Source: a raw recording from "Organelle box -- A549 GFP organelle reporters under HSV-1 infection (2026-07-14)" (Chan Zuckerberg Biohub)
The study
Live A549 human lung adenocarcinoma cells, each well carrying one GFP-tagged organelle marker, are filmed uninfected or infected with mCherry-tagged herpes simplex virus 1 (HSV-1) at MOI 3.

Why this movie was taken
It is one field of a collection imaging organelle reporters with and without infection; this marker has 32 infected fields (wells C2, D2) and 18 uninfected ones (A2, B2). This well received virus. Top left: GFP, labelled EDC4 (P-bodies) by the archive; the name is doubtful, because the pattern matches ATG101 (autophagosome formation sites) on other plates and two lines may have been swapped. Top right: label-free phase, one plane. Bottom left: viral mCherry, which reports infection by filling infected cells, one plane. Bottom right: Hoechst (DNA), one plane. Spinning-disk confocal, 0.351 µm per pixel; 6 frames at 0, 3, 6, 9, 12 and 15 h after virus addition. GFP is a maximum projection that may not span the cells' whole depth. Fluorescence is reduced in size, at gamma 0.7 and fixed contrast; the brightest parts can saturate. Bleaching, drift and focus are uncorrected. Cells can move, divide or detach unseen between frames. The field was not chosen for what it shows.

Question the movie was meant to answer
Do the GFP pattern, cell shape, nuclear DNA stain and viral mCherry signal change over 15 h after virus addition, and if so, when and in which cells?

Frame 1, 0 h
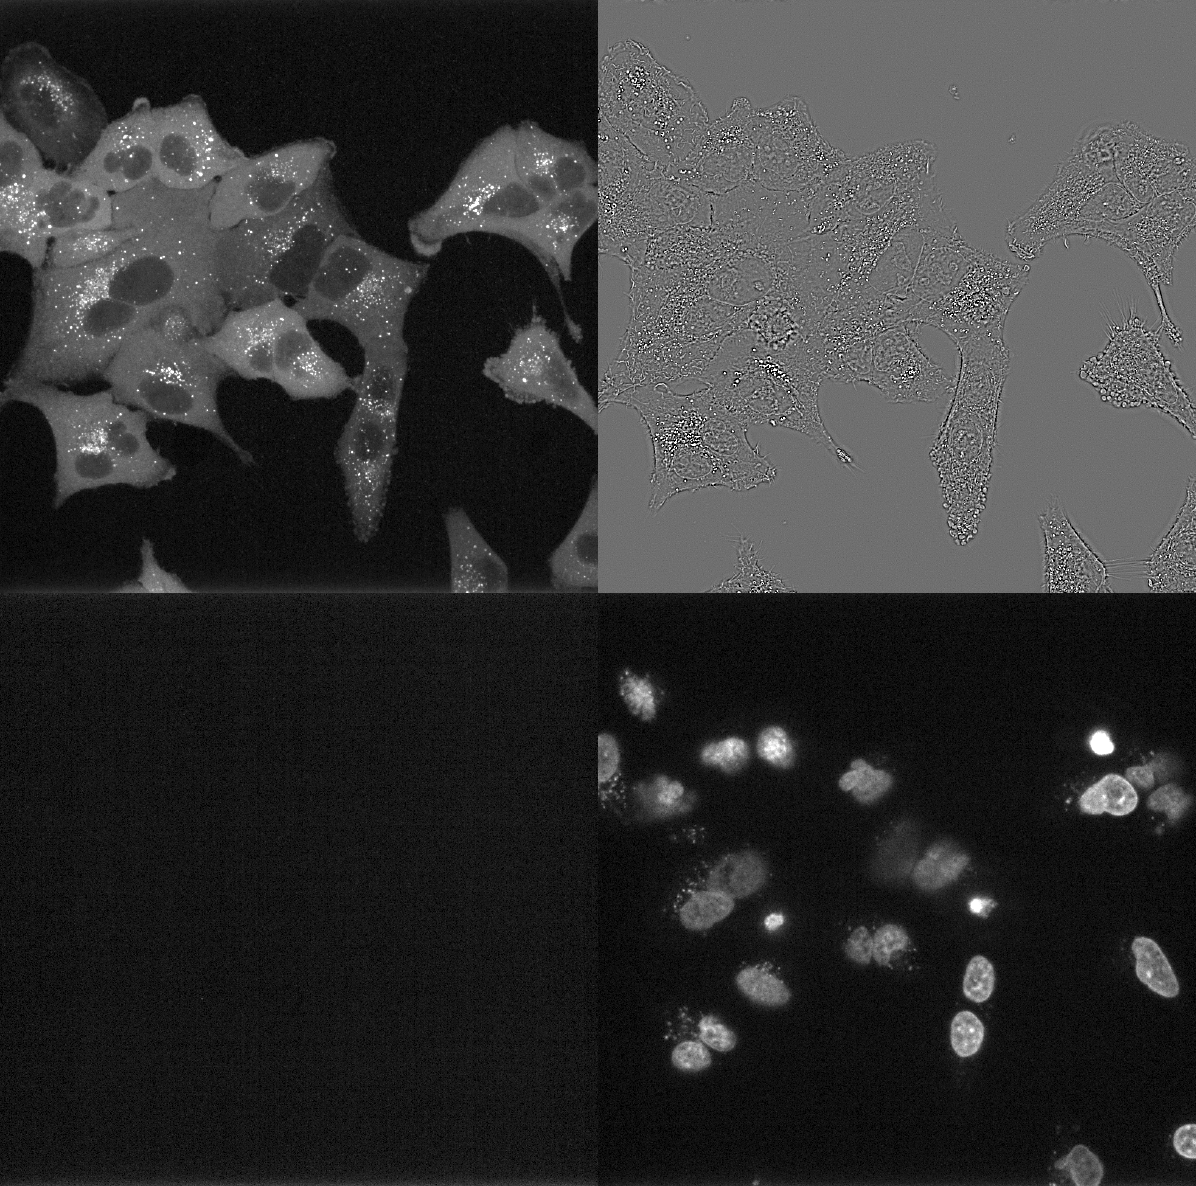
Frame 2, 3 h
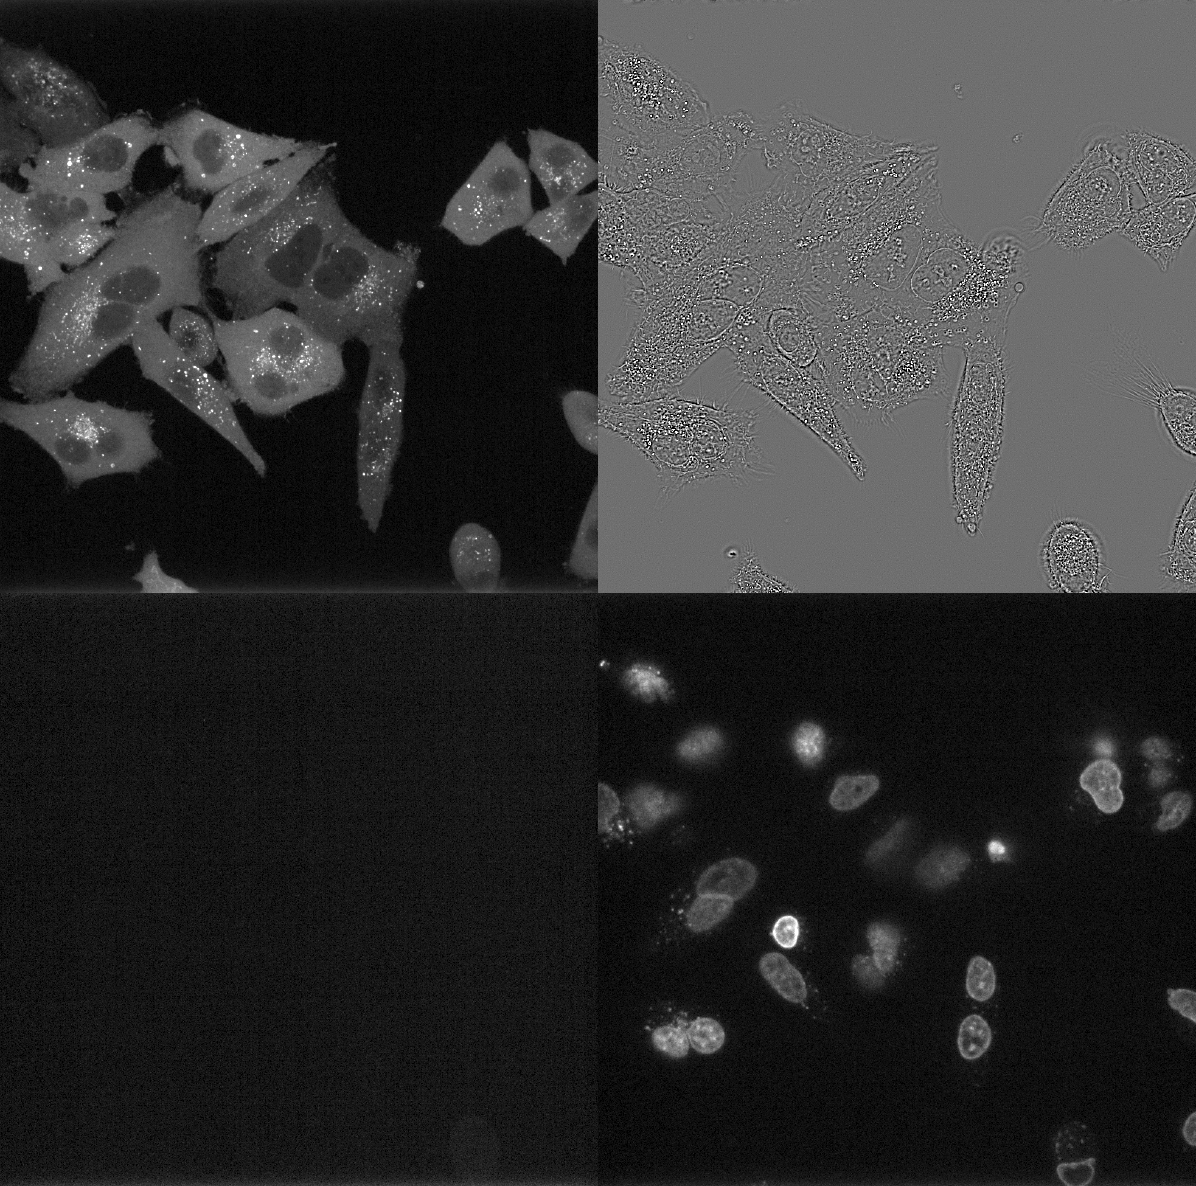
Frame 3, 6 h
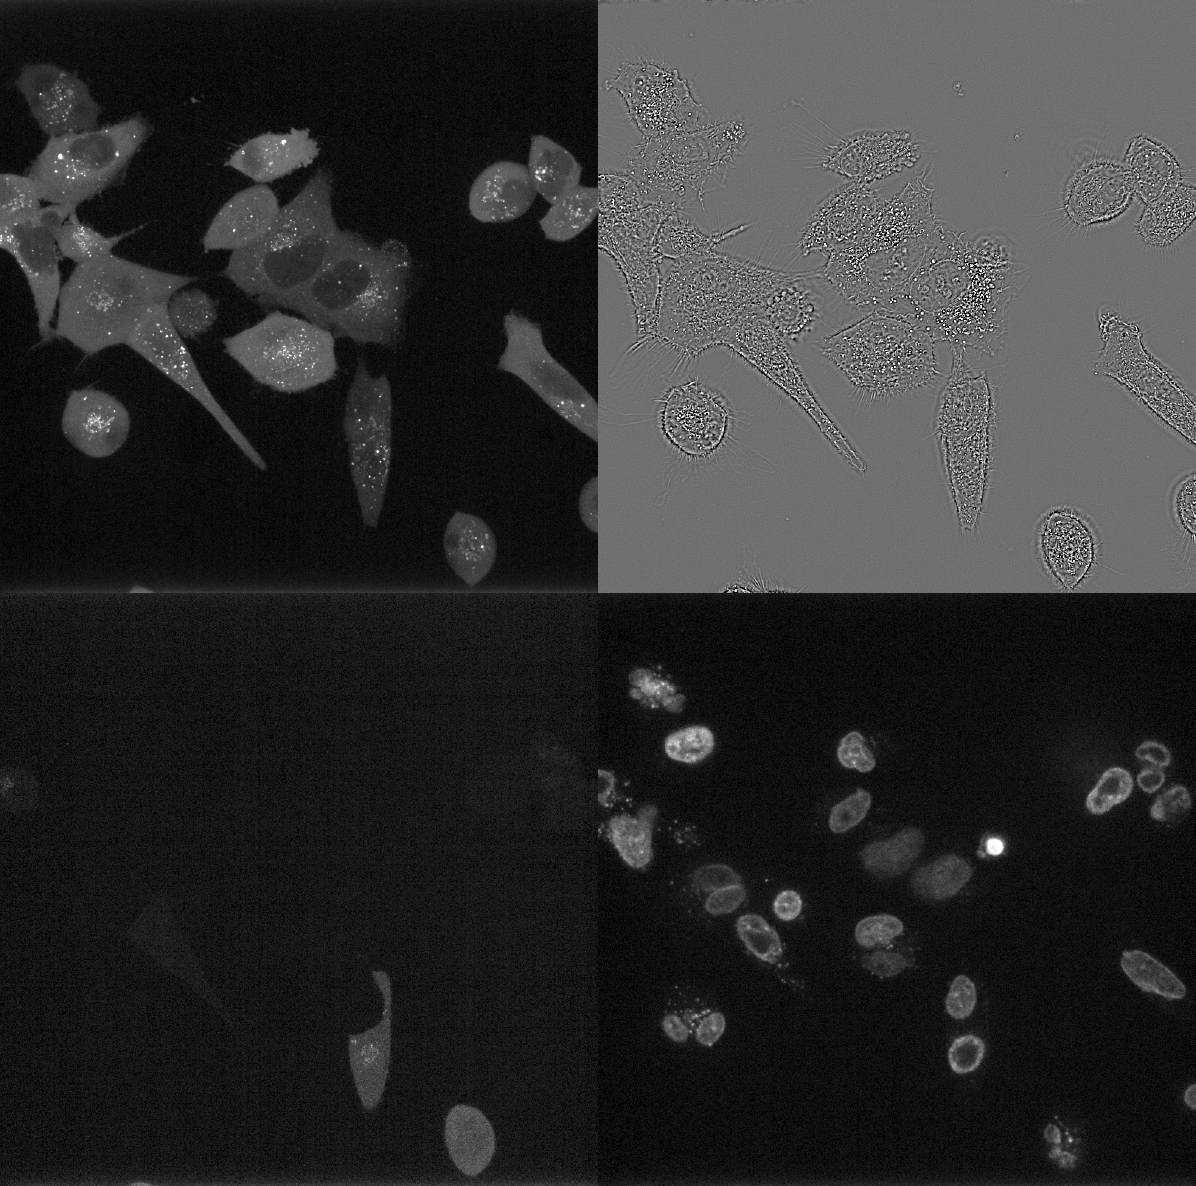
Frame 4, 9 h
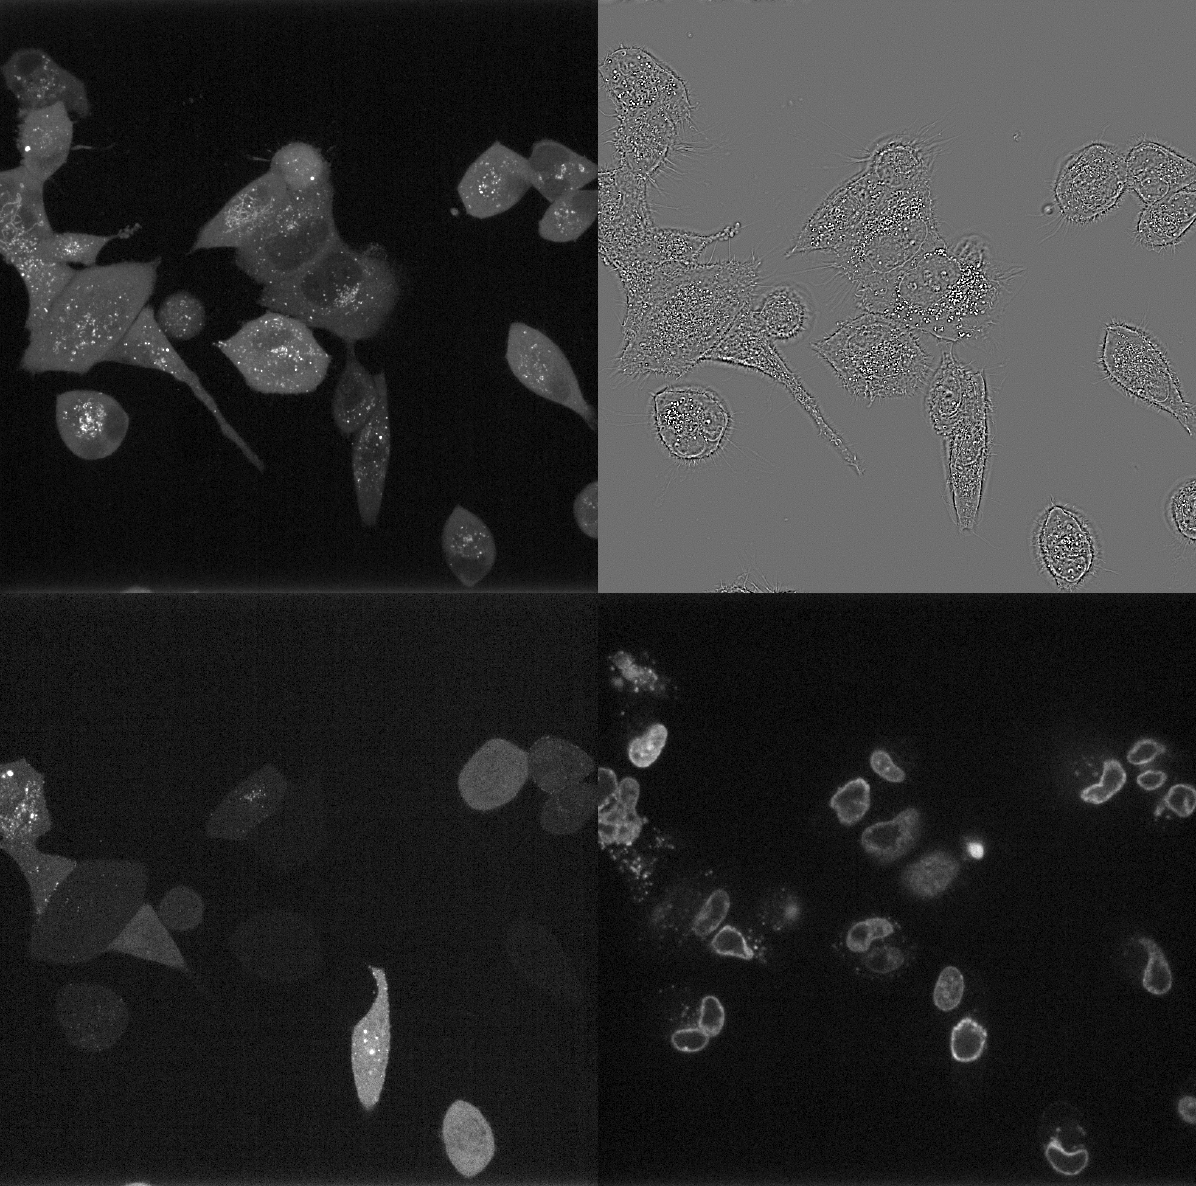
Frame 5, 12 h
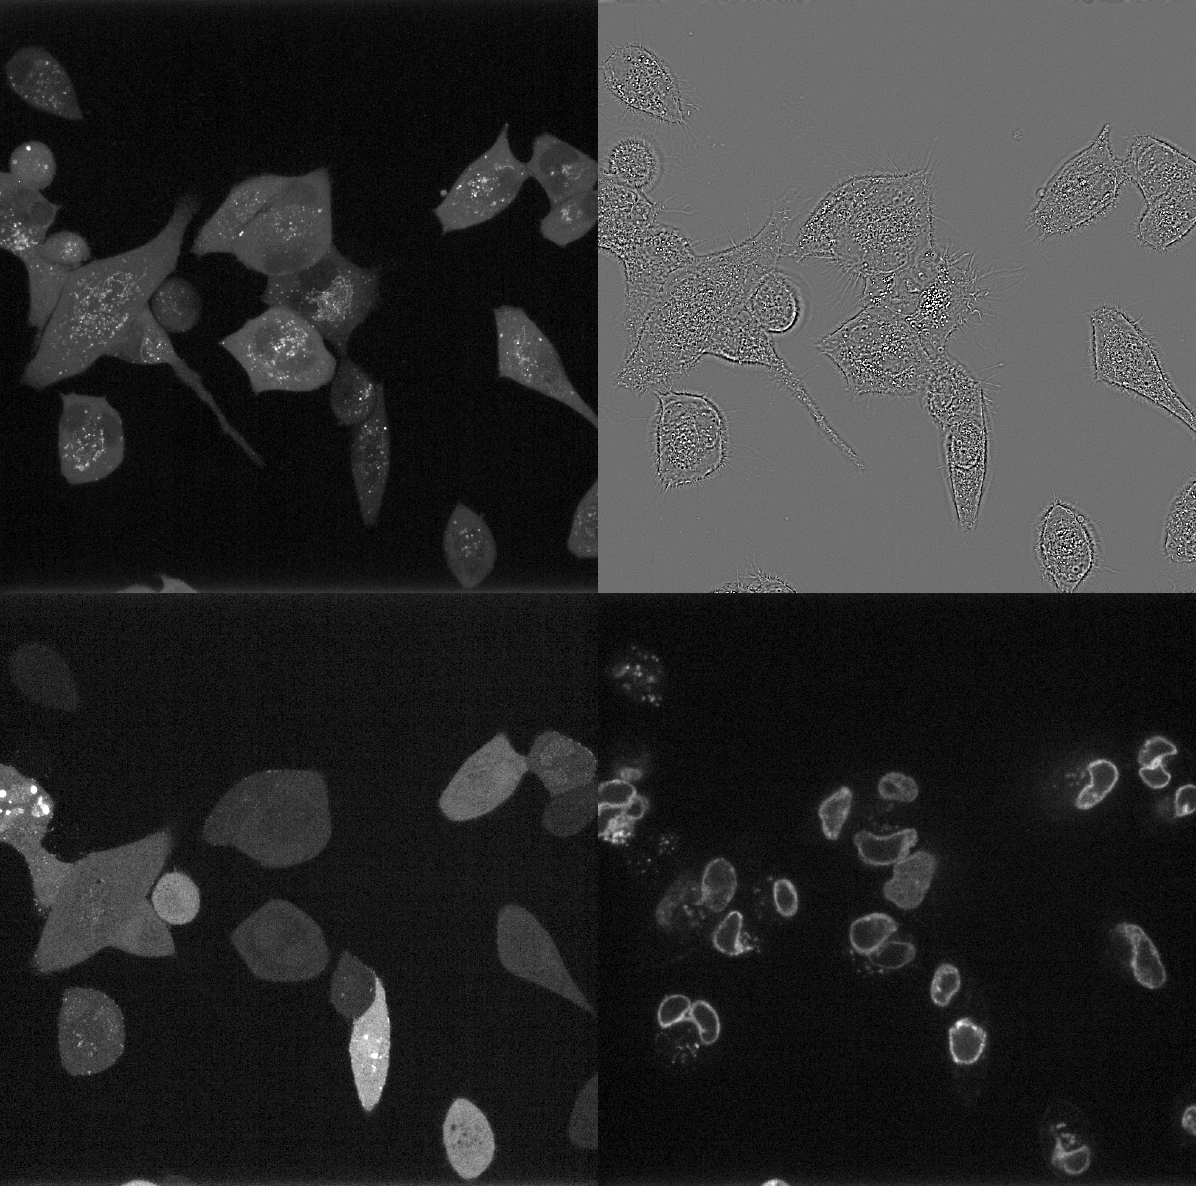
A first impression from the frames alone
Cells retract and the island breaks up before most of them have detectable viral mCherry. Seen: gaps open and edges draw in by 3 h. By 6 h the island has split and the binucleate cell is round on retraction fibres, while clear mCherry is confined to three cells. The notes record cover falling from 43% to 38% to 26%, while uninfected fields spread. Inference: adhesion or contractility changes during entry or at the immediate-early stage, before the reporter can be seen; or a signal from infected cells, the inoculum or this well acts on cells not yet infected. Another infected well held its cover until after 3 h, so a well-specific disturbance is possible. A late or dim reporter could also make the order only apparent.

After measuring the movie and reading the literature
Many cells shrink before the virus reporter shows
In four filmed fields given herpes simplex virus, 23 of 30 lung cells that could be followed had lost over a fifth of their footprint by 6 hours while the virus's red reporter was still undetectable, against 2 of 24 in two uninfected fields; what makes them shrink was not tested.

The cause of this retraction was not tested: no inactivated virus, virus-free inoculum or immediate-early stain was filmed in the movies available. What was seen is solid at field level and uneven at cell level.

In the main field a spread island draws in by 3 h and breaks into separate cells by 6 h. Cover falls from 43% to 38% to 26%. Phase texture agrees and nuclear number hardly changes, so footprint shrinks without loss of cells. The lower-left binucleate cell is nearly round at 452 µm2 at 6 h with no measurable mCherry, then lights up at 9 h. The reader's count of red cells was low: one is positive at 3 h and about 22% of cell area at 6 h.

All four infected fields measured, from two wells, lose cover by 6 h; both uninfected fields gain it. The 3 h part is narrower: cover is clearly down only in the two D2 fields. Following single cells, 23 of 30 that were reporter-negative at 6 h had lost over a fifth of their area, against 2 of 24 in uninfected fields. The main movie is the weakest, 3 of 7.

Were those dark cells infected? Of 57 reporter-negative cells at 6 h, 38 turned positive by 15 h, 4 did not and 15 were lost. Among the 23 that had shrunk, the figures are 16, 2 and 5. So shrinkage usually precedes the visible reporter in cells that later show it. That they were already infected when they shrank is inference. The reader's idea of a signal acting on uninfected cells is not needed for most, but stays open for a few: in C2_4 at 12-15 h and D2_15 at 9 h the negative cells are smaller than the positive ones. Entry and inoculum effects also stay open. Some of the lag may come from a single mCherry plane and 3 h sampling.

Several measurements cut against a tidy story. Per-cell area at 3 h is not significantly down in three of four infected fields, and in C2_4 it is down while cover is not. Field tempo gives mixed support.

The nearest paper opened (PMC7948757) finds rounding usually beginning as late gC-mCherry appears, with stress fibres altered one stage earlier. A VP22-null virus with late shutoff causes no cytopathic effect in fibroblasts, which favours viral expression over entry alone. What remains is a measured order in A549 cells with this reporter, a modest case of a known effect. Its use is practical: in these six fields, an mCherry-negative cell in an infected well cannot be assumed uninfected.

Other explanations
1. Contraction triggered by the virion or entry, without viral gene expression: about 12%. For: it precedes the reporter. Against, weakly: C2_13 and C2_4 lose little cover by 3 h. Untested.
2. Signal from infected neighbours to uninfected cells: about 6%. For: 4 of 42 followed negatives never turned positive; late negatives are smaller than positives in C2_4 (305 against 462 µm2 at 12 h; 263 against 386 at 15 h) and D2_15 at 9 h (395 against 661). Against: 38 of 42 did turn positive, and C2_4 retracts with none of 20 cells positive. Neighbours outside the field cannot be seen.
3. Inoculum, medium or handling: about 5%. The record does not say whether controls got a mock inoculum. Untested; the delayed, progressive course is only weak evidence against.
4. Disturbance of well D2 alone: about 1%. Both C2 fields retract.
5. Imaging or processing artefact as the whole cause: about 1%. Phase agrees with GFP and controls under fixed contrast rise. The single mCherry plane could still make flat cells look negative too long, which affects the size of the lag.

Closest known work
Nearest: PMC7948757 (opened). HSV-1 with eYFP-ICP0 and gC-mCherry, live imaging at 3.5-9.5 h. Rounding usually begins at stage 3, when gC-mCherry appears; stress fibres already branch at stage 2. Same: shape change around the early-to-late transition, and it may start before a late reporter. Differs: no footprint measured against reporter onset in the passages read. What is left as new is only the measured order in A549 cells with this reporter.

PMC6249643 (opened): HSV-1-GFP (CMV promoter), HeLa, MOI 10; cytopathic effect from 8-10 h, later than here.

PMC10317221 (opened): cytopathic effect is rounding and breakage of cell contacts. A VP22-null virus with late translational shutoff gives none in fibroblasts at 20 h, which favours late viral expression and so cuts against a purely early cause; other cell type, and the mutant lacks a tegument protein.

PMC10374626 (opened): single-cell HSV-1 states in HeLa and A549; subcellular reorganisation from 6 h in HeLa; no retraction timing in the passages read.

PMC12455958 and PMC5051704 (opened): nothing on retraction in the passages read.

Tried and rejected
A check failed on a panel shape mismatch; redone in checks.

Rejected: GFP threshold or bleaching (three GFP thresholds and phase agree), cell loss (nuclear counts hold), drift, D2-only effect. Dim hidden mCherry: tested by averaging over each cell after subtracting the 0 h background; cutoffs 2, 3 and 5 agree on the 6 h area drop, and control cells stay at or below 3 through 15 h.

Withdrawn from my first draft: that reporter-negative cells are generally as small as positive ones (true in C2_13 and roughly in C2_4 at 9 h, false in D2_15 at 9 h and C2_4 later); that field tempo is strong evidence for one infection clock; that C2 runs a fixed 3 h late. The bystander rival is raised.

Could processing have made it? The GFP maximum projection can miss thin edges, but phase shows the same fall. mCherry is one plane, so very thin cells may read low; the round lower-left cell at 6 h is dark too, but this is not excluded for all. Averaging can hide mCherry below about 2-3 units. Three-hour sampling hides order within a gap. Fields were drawn from a larger set: 4 of 32 infected and 2 of 18 uninfected were measured, and fields of a well are not independent.

Limits: automatic linking (45 px limit) was not checked by hand; 15 of 57 were lost; splitting of touching or binucleate cells at 0-3 h is approximate; p values are descriptive.

